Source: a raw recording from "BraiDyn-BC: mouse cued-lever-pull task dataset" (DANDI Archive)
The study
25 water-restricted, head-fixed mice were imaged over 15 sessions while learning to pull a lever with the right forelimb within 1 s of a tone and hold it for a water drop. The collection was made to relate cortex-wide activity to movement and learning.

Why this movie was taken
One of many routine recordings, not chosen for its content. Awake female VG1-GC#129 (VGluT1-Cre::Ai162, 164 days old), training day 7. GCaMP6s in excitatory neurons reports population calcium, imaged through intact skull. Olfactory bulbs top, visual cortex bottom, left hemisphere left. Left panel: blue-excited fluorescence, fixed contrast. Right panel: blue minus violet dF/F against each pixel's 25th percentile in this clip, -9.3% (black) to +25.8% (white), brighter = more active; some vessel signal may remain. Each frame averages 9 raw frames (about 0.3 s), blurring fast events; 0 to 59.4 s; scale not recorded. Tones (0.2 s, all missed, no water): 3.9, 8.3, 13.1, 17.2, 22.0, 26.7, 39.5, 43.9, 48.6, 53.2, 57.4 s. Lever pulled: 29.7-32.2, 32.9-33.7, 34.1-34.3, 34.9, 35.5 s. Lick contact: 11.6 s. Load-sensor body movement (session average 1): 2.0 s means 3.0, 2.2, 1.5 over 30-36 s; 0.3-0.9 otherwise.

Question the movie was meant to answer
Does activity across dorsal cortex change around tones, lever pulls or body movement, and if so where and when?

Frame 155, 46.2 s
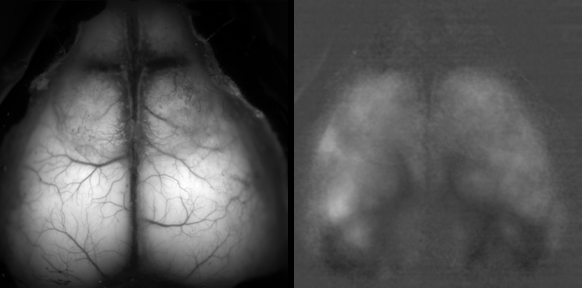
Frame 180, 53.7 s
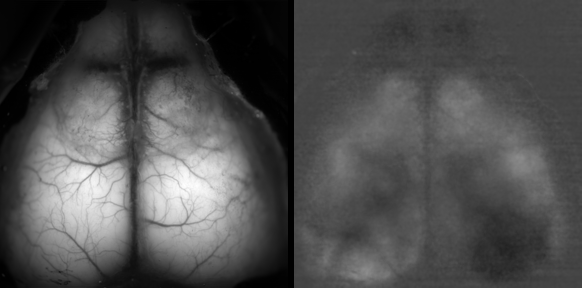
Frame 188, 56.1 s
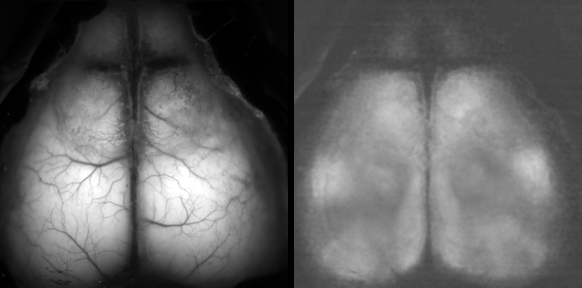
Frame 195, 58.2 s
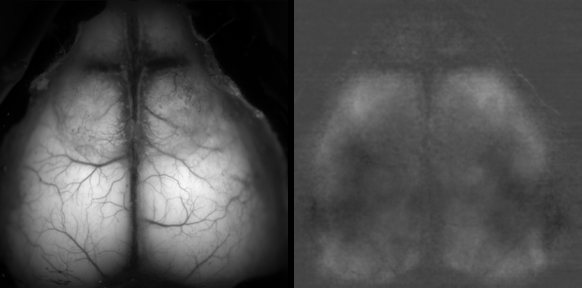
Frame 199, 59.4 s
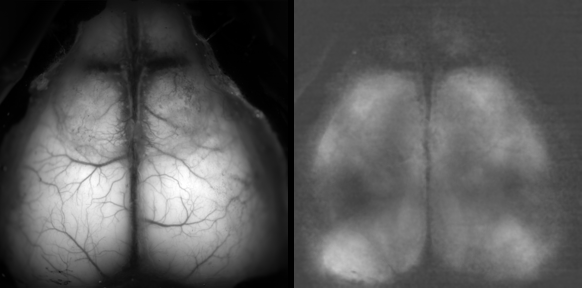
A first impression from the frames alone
Left visual cortex enters a strong, repeatedly re-igniting state that the right does not share. Seen: left visual cortex is much stronger than the right at 50.7 and 52.5 s, where it exceeds the display range. It collapses by 53.7 s, re-ignites as a compact patch at 54.0-54.3 s, stays high to 55.8 s, then loses its excess within one frame as lateral sensory and frontal cortex rise. Earlier bursts favoured either side (right at 13.5 and 25.2 s, left at 4.8 s), but from 28.5 s on most large visual bursts shown are left-biased. Known: visual areas are linked across the callosum, and spontaneous activity is usually fairly bilateral. Some transgenic GCaMP lines also show abnormal epileptiform cortical events. Inference: right-eye input, asymmetric eye or eyelid state, or focal hyperexcitability are all possible, and the late lateralisation suggests that something changed slowly during the minute.

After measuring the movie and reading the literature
Left visual cortex briefly outshines right
For about six seconds the left visual cortex of a quietly sitting mouse was roughly twice as active as the right, but lasting one-sided visual bursts appeared in five of the six one-minute clips examined (eight left, four right), so this looks like a strong example of partly independent fluctuation, with its trigger unknown.

What cannot be tested comes first: there is no eye video, full-rate or separate violet movie, electrical recording or whole session here, so the cause of this event stays open.

Between about 50 and 56 s, while the mouse moved little, left posterior visual cortex was about twice as active as the right. Over each side's own hot spot the left averaged 22.5% against 9.9% in frames 169-176 and 17.4% against 7.6% in frames 181-187. The drop, the second burst from 54 s and the loss of excess between frames 187 and 188 are in the traces. Uncorrected blue fluorescence shows it, while the implied violet difference is small and opposite; raw images show no hair, shadow or vessel shift. Averaging and baseline choice cannot create this time course.

The framing is too strong. The right side rises at onset and again at 55.5 s, and the two hot spots correlate 0.83. Late lateralisation is borderline (p=0.052) and halves without the event. Peaks were left-leaning in 10 of 12 bursts before 28.5 s and 10 of 13 after, with larger excess later. At 57.0 s both sides fire almost equally.

Other clips put it in context. Visual cortex has the lowest left-right correlation of five regions in 6 of 6 clips from four mice. One-sided visual episodes lasting at least 0.9 s occur in 5 of 6 clips: 12 episodes, 8 left and 4 right. Scaled to each side's own variability, the same mouse on day 11 has larger excesses on both sides.

Some results go against an ordinary reading. The event exceeds surrogates (p=0.0028), as only one other clip does. One clip has no such episode. This mouse leans left, 7 to 2, so a stable side preference, head tilt or optics may contribute.

The likeliest description is a strong, partly independent fluctuation of one visual cortex. Eye movement, eyelid state or stray light might drive it, untested: saccades alter V1 firing even after retinal block, but the authors worked in darkness with a light shield. Epileptiform activity is unlikely: reported GCaMP-line events are brief, anterolateral and nearly always bilateral, and induced V1 seizures spread widely; brief spikes would, however, be hidden here. A rebound after bulb-active bouts fits this clip (p=0.014) but 0 of 5 others.

The source passages read do not mention the asymmetry. The nearest paper, on awake resting mice, names non-visual areas as the strong bilateral pairs; what remains new is only the description of single one-sided bursts.

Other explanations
(1) Right-eye input, saccade, blink or eyelid asymmetry as the driver: about 0.5, compatible with the above, UNTESTED. For: crossed visual pathway; saccades alter V1 firing even after retinal block (PMC9534749). Against: darkness and a light shield.
(2) Focal hyperexcitability/epileptiform: 0.04. Against: reported GCaMP-line events are brief, mostly anterolateral, nearly always bilaterally symmetric; induced V1 seizures spread over the visual cortex and beyond and exceed normal responses by orders of magnitude (abstract). Here left peaks (about 25%) are close to other bursts in the clip (20-23%) and stay in visual cortex. For: 0.3 s averaging hides brief spikes; an exceptional one-sided event was confirmed.
(3) Slow change of state during the minute: 0.1. p=0.052, halved without the event.
(4) Stable left lean in this mouse (biology, head tilt or optics): 0.25 as a contributor. 7 L to 2 R episodes in three clips; right lateral cortex is dimmer (8,156 vs 10,568). Gain scaling does not remove the event.
(5) Haemodynamic, hair or illumination artefact: 0.03.
(6) Rebound after olfactory-bulb-active bouts: 0.1. p=0.014 here on 4 events; 0 of 5 other movies (p 0.16-0.64).

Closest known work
Nearest: PMC7723052 (opened, passages): awake Thy1-GCaMP6s rest; strong interhemispheric links named for retrosplenial, M1 and hindlimb areas, with visual areas not named. Same: the strongest bilateral pairs are outside visual cortex. Left as new: single seconds-long one-sided bursts, with counts.
PMC5648115 (opened, passages): awake homotopic maps, more focal than under anaesthesia; no event asymmetry.
PMC9534749 (opened, passages): V1 neurons respond to saccade direction even with TTX-blinded eyes; left V1 units only.
PMC5604087 (opened, passages): epileptiform GCaMP-line events, brief and nearly always bilateral; differs.
PMC5550430 (opened, passages): picrotoxin V1 seizures (median 8.6 s; interictal 0.5 s), spreading widely; differs.
No paper found plotting this event type; searches covered open titles and abstracts only.

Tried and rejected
Mirrored right ROI: misses part of the right hot spot and exaggerates the gap; replaced by own-hot-spot ROI, occipital quadrant and top-300-pixel mean. Tone alignment: none. Movement correlation: at most 0.33 at 4-6 s lag here, weak and inconsistent elsewhere. Olfactory-bulb falls: this movie only. Half-minute shift: borderline. Gain scaling: event stays (1.32) but is no longer the largest. Processing: the 0.3 s averaging and 1 px smoothing cannot make a one-sided 6 s excess; the per-pixel 25th-percentile baseline from one minute can shift an offset, not create the time course; the excerpt does make the 'late' trend untestable.

